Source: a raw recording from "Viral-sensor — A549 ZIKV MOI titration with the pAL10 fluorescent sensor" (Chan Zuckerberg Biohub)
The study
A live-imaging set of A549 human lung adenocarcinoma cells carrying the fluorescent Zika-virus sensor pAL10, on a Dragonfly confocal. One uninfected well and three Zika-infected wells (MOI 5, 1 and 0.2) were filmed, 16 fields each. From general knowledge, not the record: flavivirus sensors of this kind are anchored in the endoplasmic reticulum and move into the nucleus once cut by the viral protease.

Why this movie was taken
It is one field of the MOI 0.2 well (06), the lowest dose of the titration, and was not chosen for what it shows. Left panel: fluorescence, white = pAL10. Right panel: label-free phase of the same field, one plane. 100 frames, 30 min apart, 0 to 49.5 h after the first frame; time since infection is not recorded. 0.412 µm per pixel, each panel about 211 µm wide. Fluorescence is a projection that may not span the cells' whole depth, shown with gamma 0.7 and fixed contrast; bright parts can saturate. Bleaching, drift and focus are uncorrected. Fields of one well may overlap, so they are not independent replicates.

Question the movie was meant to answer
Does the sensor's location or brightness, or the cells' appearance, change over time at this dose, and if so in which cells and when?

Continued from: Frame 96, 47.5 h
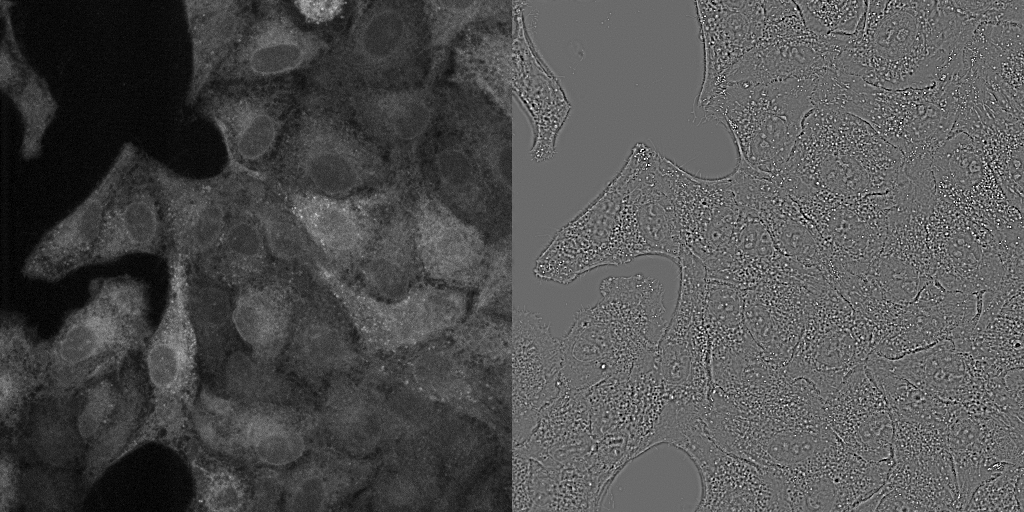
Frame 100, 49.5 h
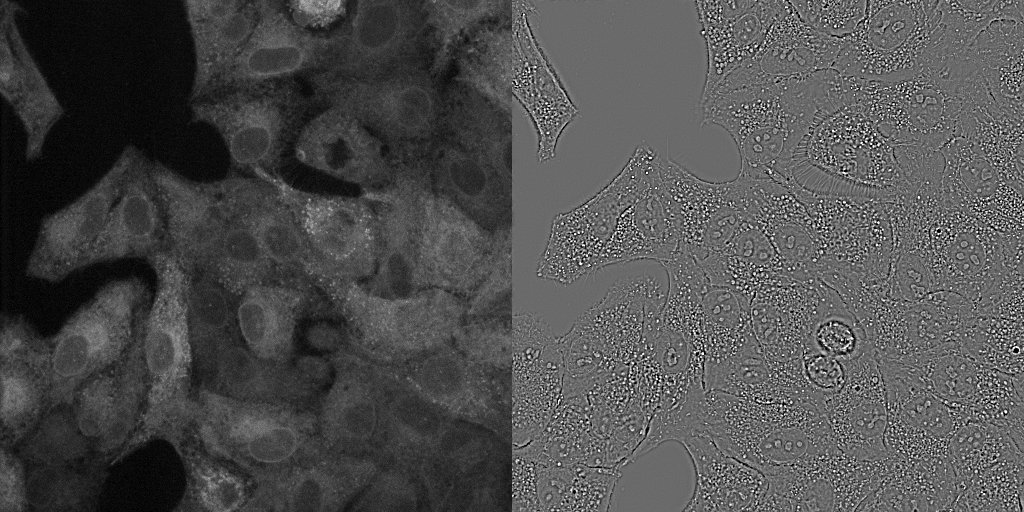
The sheet is still dividing as the movie ends. A dim interior cell is flat at 48.5 h, contracts by 49 h with pAL10 around a ragged dark area, probably chromosomes, and becomes two rounded daughters by 49.5 h. They are dim in fluorescence, probably because they bulge above the imaged depth. A large cell nearby keeps a rimmed, dark nucleus through 49 h, then pulls back onto a fan of retraction fibres by 49.5 h with a ragged dark central area, probably in mitosis, opening a gap.

The granular cell's nucleus stays at about three quarters of its cytoplasmic signal at 48 and 49 h, so cleavage is unlikely. The round cell at the upper limit has now persisted for about 4 h, probably dying or arrested, with no sign of why. Sharper granules in the last frame probably reflect focus, not vacuolation.

Across 49.5 h, therefore, no readable cell in this field releases pAL10 or shows clear virus-linked damage. The sensor itself works in this experiment: in an MOI 5 field nuclei begin to fill within about 11 to 13 h and many are bright by 17 h, and in another field of this same well some cells have nuclei several times brighter than their cytoplasm. These cells are therefore most likely uninfected, or infected too late or too weakly to show.

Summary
A549 cells carry pAL10, which in related sensors stays on ER membrane until viral protease cuts it and a fragment enters the nucleus (PMC12336820). Here pAL10 marked cytoplasm and nuclear envelope at 0 h, with darker nuclei, and that pattern held to 49.5 h. The sheet kept cycling and roughly doubled the area it covered, from about 37% to 77% of the field. Cells rounded, pAL10 stayed out of the chromosome region, and daughters usually respread with rimmed nuclei within one to three hours, from 2-3 h to the last division at 49-49.5 h. Edge cells ruffled, migrated and bridged gaps. Cells dividing at the margin opened it at 37.5 and 43 h, and their daughters refilled it by about 40 and 45.5 h. Nuclear contrast faded in some cells at 16.5, 30 and 31-32.5 h, then returned, so compaction or overlap is the likely cause. A very bright round body at about 28-31.5 h and a round cell from 45.5 h to the end, probably dying or arrested, are unexplained.

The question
In this field the answer is no for sensor location: no readable cell shows lasting nuclear pAL10. The granular cell, ambiguous at 30-35 h, has a nucleus at about 60 to 85% of its cytoplasm from 36.5 to 49 h. Appearance changes through division, migration and more visible granules, none clearly virus-linked. Typical cell brightness falls by about a third, but it falls by 40 to 50% in two uninfected fields, so this is not a sign of infection; bleaching, focus or lower expression could cause it. The negative is meaningful because the sensor responds elsewhere: in one MOI 5 field nuclei begin to fill at about 11-13 h, many are bright by 17 h, and much of the cell cover is later lost. In another field of this same well, more cells gain bright nuclei over time, although two already had them at 0 h. One field therefore cannot represent the dose. Silent or late infection cannot be ruled out, since no independent viral marker is shown and time since infection is unknown.

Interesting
1. The well is patchy: this field stays negative for 49.5 h while another shows cell after cell with nuclear pAL10. Local virus spread from a few first infected cells is a likely cause, chance another. The two cells already bright at 0 h could be early infection or sensor that is nuclear without virus. Staining for viral envelope protein and mapping positive cells across the well would separate these. I am confident of the difference, less of its cause.

2. pAL10 becomes punctate in some cells, in upper cells at 16.5 h and the granular cell at 37.5 and 49.5 h. Strongly punctate cells also occur in uninfected fields, so virus is not needed. Lysosomal delivery or ER turnover could do this; lysosome and ER-phagy markers would separate them.

3. Edge divisions open the margin but hardly set back its advance: cells contract onto retraction fibres, and daughters refill the space (37.5-40 h, 43-45.5 h). In other cells such fibres guide daughters back to the mother's footprint (PMC7614879). I am confident of the sequence, less of the guidance here. Imaging integrins, or cutting fibres by laser, would test it.

